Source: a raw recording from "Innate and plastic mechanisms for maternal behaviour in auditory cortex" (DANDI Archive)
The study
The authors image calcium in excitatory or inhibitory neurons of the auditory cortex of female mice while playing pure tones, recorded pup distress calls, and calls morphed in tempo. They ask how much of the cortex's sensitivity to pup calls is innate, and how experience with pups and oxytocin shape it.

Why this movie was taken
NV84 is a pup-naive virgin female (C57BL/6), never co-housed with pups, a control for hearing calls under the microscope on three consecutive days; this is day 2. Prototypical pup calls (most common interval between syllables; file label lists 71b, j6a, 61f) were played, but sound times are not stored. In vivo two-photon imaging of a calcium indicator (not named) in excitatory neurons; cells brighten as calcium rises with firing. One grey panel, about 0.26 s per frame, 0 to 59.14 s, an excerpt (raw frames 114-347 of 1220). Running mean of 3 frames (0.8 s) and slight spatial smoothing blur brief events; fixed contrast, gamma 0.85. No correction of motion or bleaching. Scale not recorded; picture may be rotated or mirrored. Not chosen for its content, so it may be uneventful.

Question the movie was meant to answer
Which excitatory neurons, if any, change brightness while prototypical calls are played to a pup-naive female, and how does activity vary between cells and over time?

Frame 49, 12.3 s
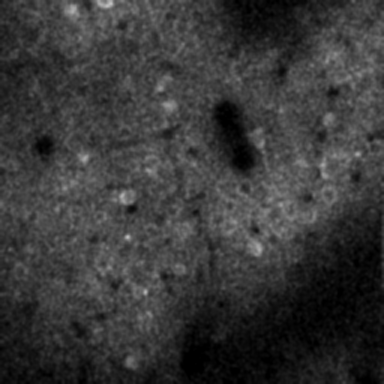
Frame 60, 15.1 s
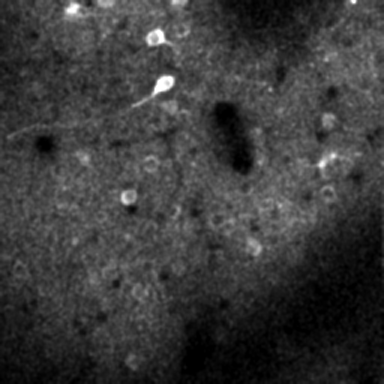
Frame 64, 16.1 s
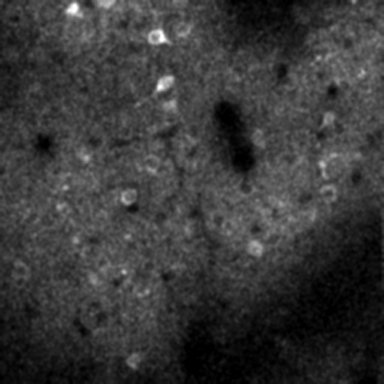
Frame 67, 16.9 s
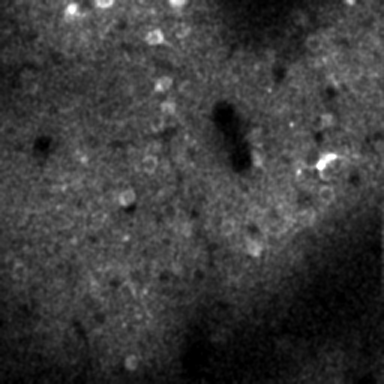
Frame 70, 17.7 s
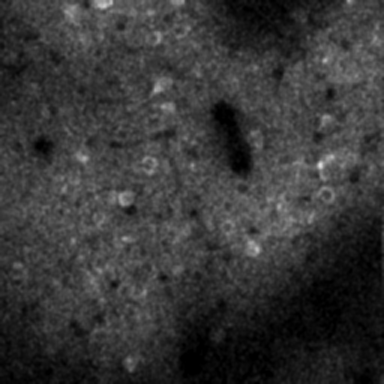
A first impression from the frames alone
A different set of cells is active while the brain is displaced, and the two dominant cells return as it ends. Seen: the brain slides sideways, mainly from about 11.5 to 18 s. In that period the upper-edge cell, the burst pair and the curved neurite have their strongest activity, while the compact neuron and small structure stay dim. These two brighten together from 17.9 s, as the others fade. Known: brain movement under a window often accompanies body movement, and locomotion and arousal alter auditory cortex activity. Inference: a behavioural state change may have switched the active ensemble. A depth shift could hide the small structure, and this is one episode.

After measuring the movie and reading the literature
Different neurons fire while the brain shifts
While a mouse's brain slid about seven pixels under the microscope, several usually quiet auditory-cortex neurons lit up and the two busiest spots stayed dark; this happened during one large slide, repeated only in part in another recording, and whether the animal's state or chance caused it is untested.

Auditory cortex does more than listen: when a mouse moves, some of its neurons become more active and others less. The first reader suspected such a change in this pup-naive female, because a different set of cells glowed while the brain slid sideways. The decisive test, a record of movement or of sound times, does not exist, so the cause stays open.

Other slides give limited support. Of three recordings with a slide above 2 px, the main one shows the full pattern, the same mouse on day 1 part of it, and a mother none; neither of the last two has an excess of active cells (4 of 38 and 4 of 36 groups, p=0.16 and 0.34).

In the main movie the pattern is visible. The tissue shifts by about 7 px at 14.3 s and needs until about 32 s to return. All four named structures reach their maximum between 14 and 17 s, while the compact neuron stays at 132-281 units against a maximum of 1866. Of 55 grouped regions 14 peak at large displacement, 4.7 expected (p=0.026); of the 27 brightest, 6 do.

The bursts are not produced by the slide alone. The burst pair fires at 14.8 s while displacement is slightly falling, and the edge cell is about nine times brighter on the way back than on the way out at 4 px. But the plane of focus did change: inactive structure matches its reference less well (0.79-0.82 against 0.84) and the compact neuron thins to a ring. This could explain the small structure's dimness, though by inference not the loss of the compact neuron's large transients.

The switch story fails on timing. The compact neuron was quiet from 4.9 s, before the main slide, and restarted at 17.9 s with 3 px remaining; it was fully active at 26.4 s with 2.3 px left. The curved neurite fires without any slide in the next recording. The same compact neuron (matched at r=0.93) was silent in the day 1 slide too, so in 2 of 2, but again from several seconds earlier, and such silence is not rare for it (p=0.155 and 0.172).

I favour a movement or arousal event with sparse real firing (about 45%) over coincidence (about 40%), narrowly. Mixed increases and decreases with running are established: 335 of 647 neurons up, 155 down (PMC10499203), and twitches excite or suppress subsets (PMC13326863). Axial artefacts are known as well (PMC7318612). What is left as new is one neuron in two slides. The source paper could not be opened.

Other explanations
1. Coincidence of sparse spontaneous or sound-driven firing with an unrelated slide (about 40%). For: one full episode; silence starts before both slides; compact-neuron silence not rare after allowing for attenuation (p=0.155, 0.172); small structure has quiet runs at 1.5-9 s and 25.3-32 s without large slides; population activity around 2 s without a slide; no excess in 2 of 2 other slides. Against: excess in the main movie (14 of 55 groups, p=0.026), and a cell bursting at slide onset on day 1.

2. Focal-plane change as the full explanation (about 10%), though almost certainly a contributor. For: inactive structure matches the reference at 0.79-0.82 against 0.843 +/- 0.009 (one undisplaced window also reached 0.81); compact floor falls from about 300 to 132; filled blob becomes ring. Against: burst onset at 14.8 s, edge-cell hysteresis (in-plane displacement is only a proxy for depth), and the jump at 17.9 s with displacement unchanged (3.11 to 3.14 px). It remains sufficient for the small structure's dimming.

3. A sound startled the mouse, giving motion and evoked firing (about 5%): untestable without sound times.

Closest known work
Nearest: PMC10499203 (passages read). Two-photon L2/3 auditory cortex; ongoing activity of 335 of 647 neurons correlates positively and 155 of 647 negatively with running speed. Same: mixed increase and decrease among neighbours. Differs: running measured, many neurons. Left as new here: at most one neuron silent in 2 of 2 slides on two days, with cause unknown.

PMC13326863 (passages read): excitatory L2/3 auditory cortex neurons, subsets excited or suppressed by spontaneous whisking/twitches and different responses when sounds trigger them. Differs: videography.

PMC6751373 (passages read): electrode recordings; movement lowers evoked spiking on average; reviews conflicting effects on spontaneous firing.

PMC7318612 (passages read): axial motion during running brightens some small structures and dims others; the artefact that could affect the small structure here.

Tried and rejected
- Lateral slide carrying the edge cell into the field: rejected; tissue moves up towards that edge, and brightness differs about 9-fold at matched displacement.
- Depth shift as sole cause for the compact neuron: rejected (still visible; returns at unchanged displacement).
- 'Switched off by displacement' for the compact neuron: rejected (quiet from 4.9 s). For the small structure: undecided.
- 'Return as displacement ends': rejected (about 3 px remains).
- General rise of activity with displacement: absent in 2 of 2 other slides.
- General silence of the most active cells: absent in the mother; mixed on day 1.
- Stimulus period from autocorrelation: weak peak near 13.6 s (0.25), not interpretable.

Processing: the running mean of 3 frames blurs timing by about +/-0.26 s and cannot create 6 s of silence or several-second bursts; single-plane imaging (no projection) leaves depth uncorrected and can dim small structures; fixed contrast clips the brightest pixels at 255, so peaks are lower bounds; frame averaging during motion may soften the image; the 59 s excerpt limits the main recording to one large slide and makes shift tests weak. Windows were chosen after seeing the data, with no correction for multiple tests; p values are indicative. A check registration failed and was rerun.

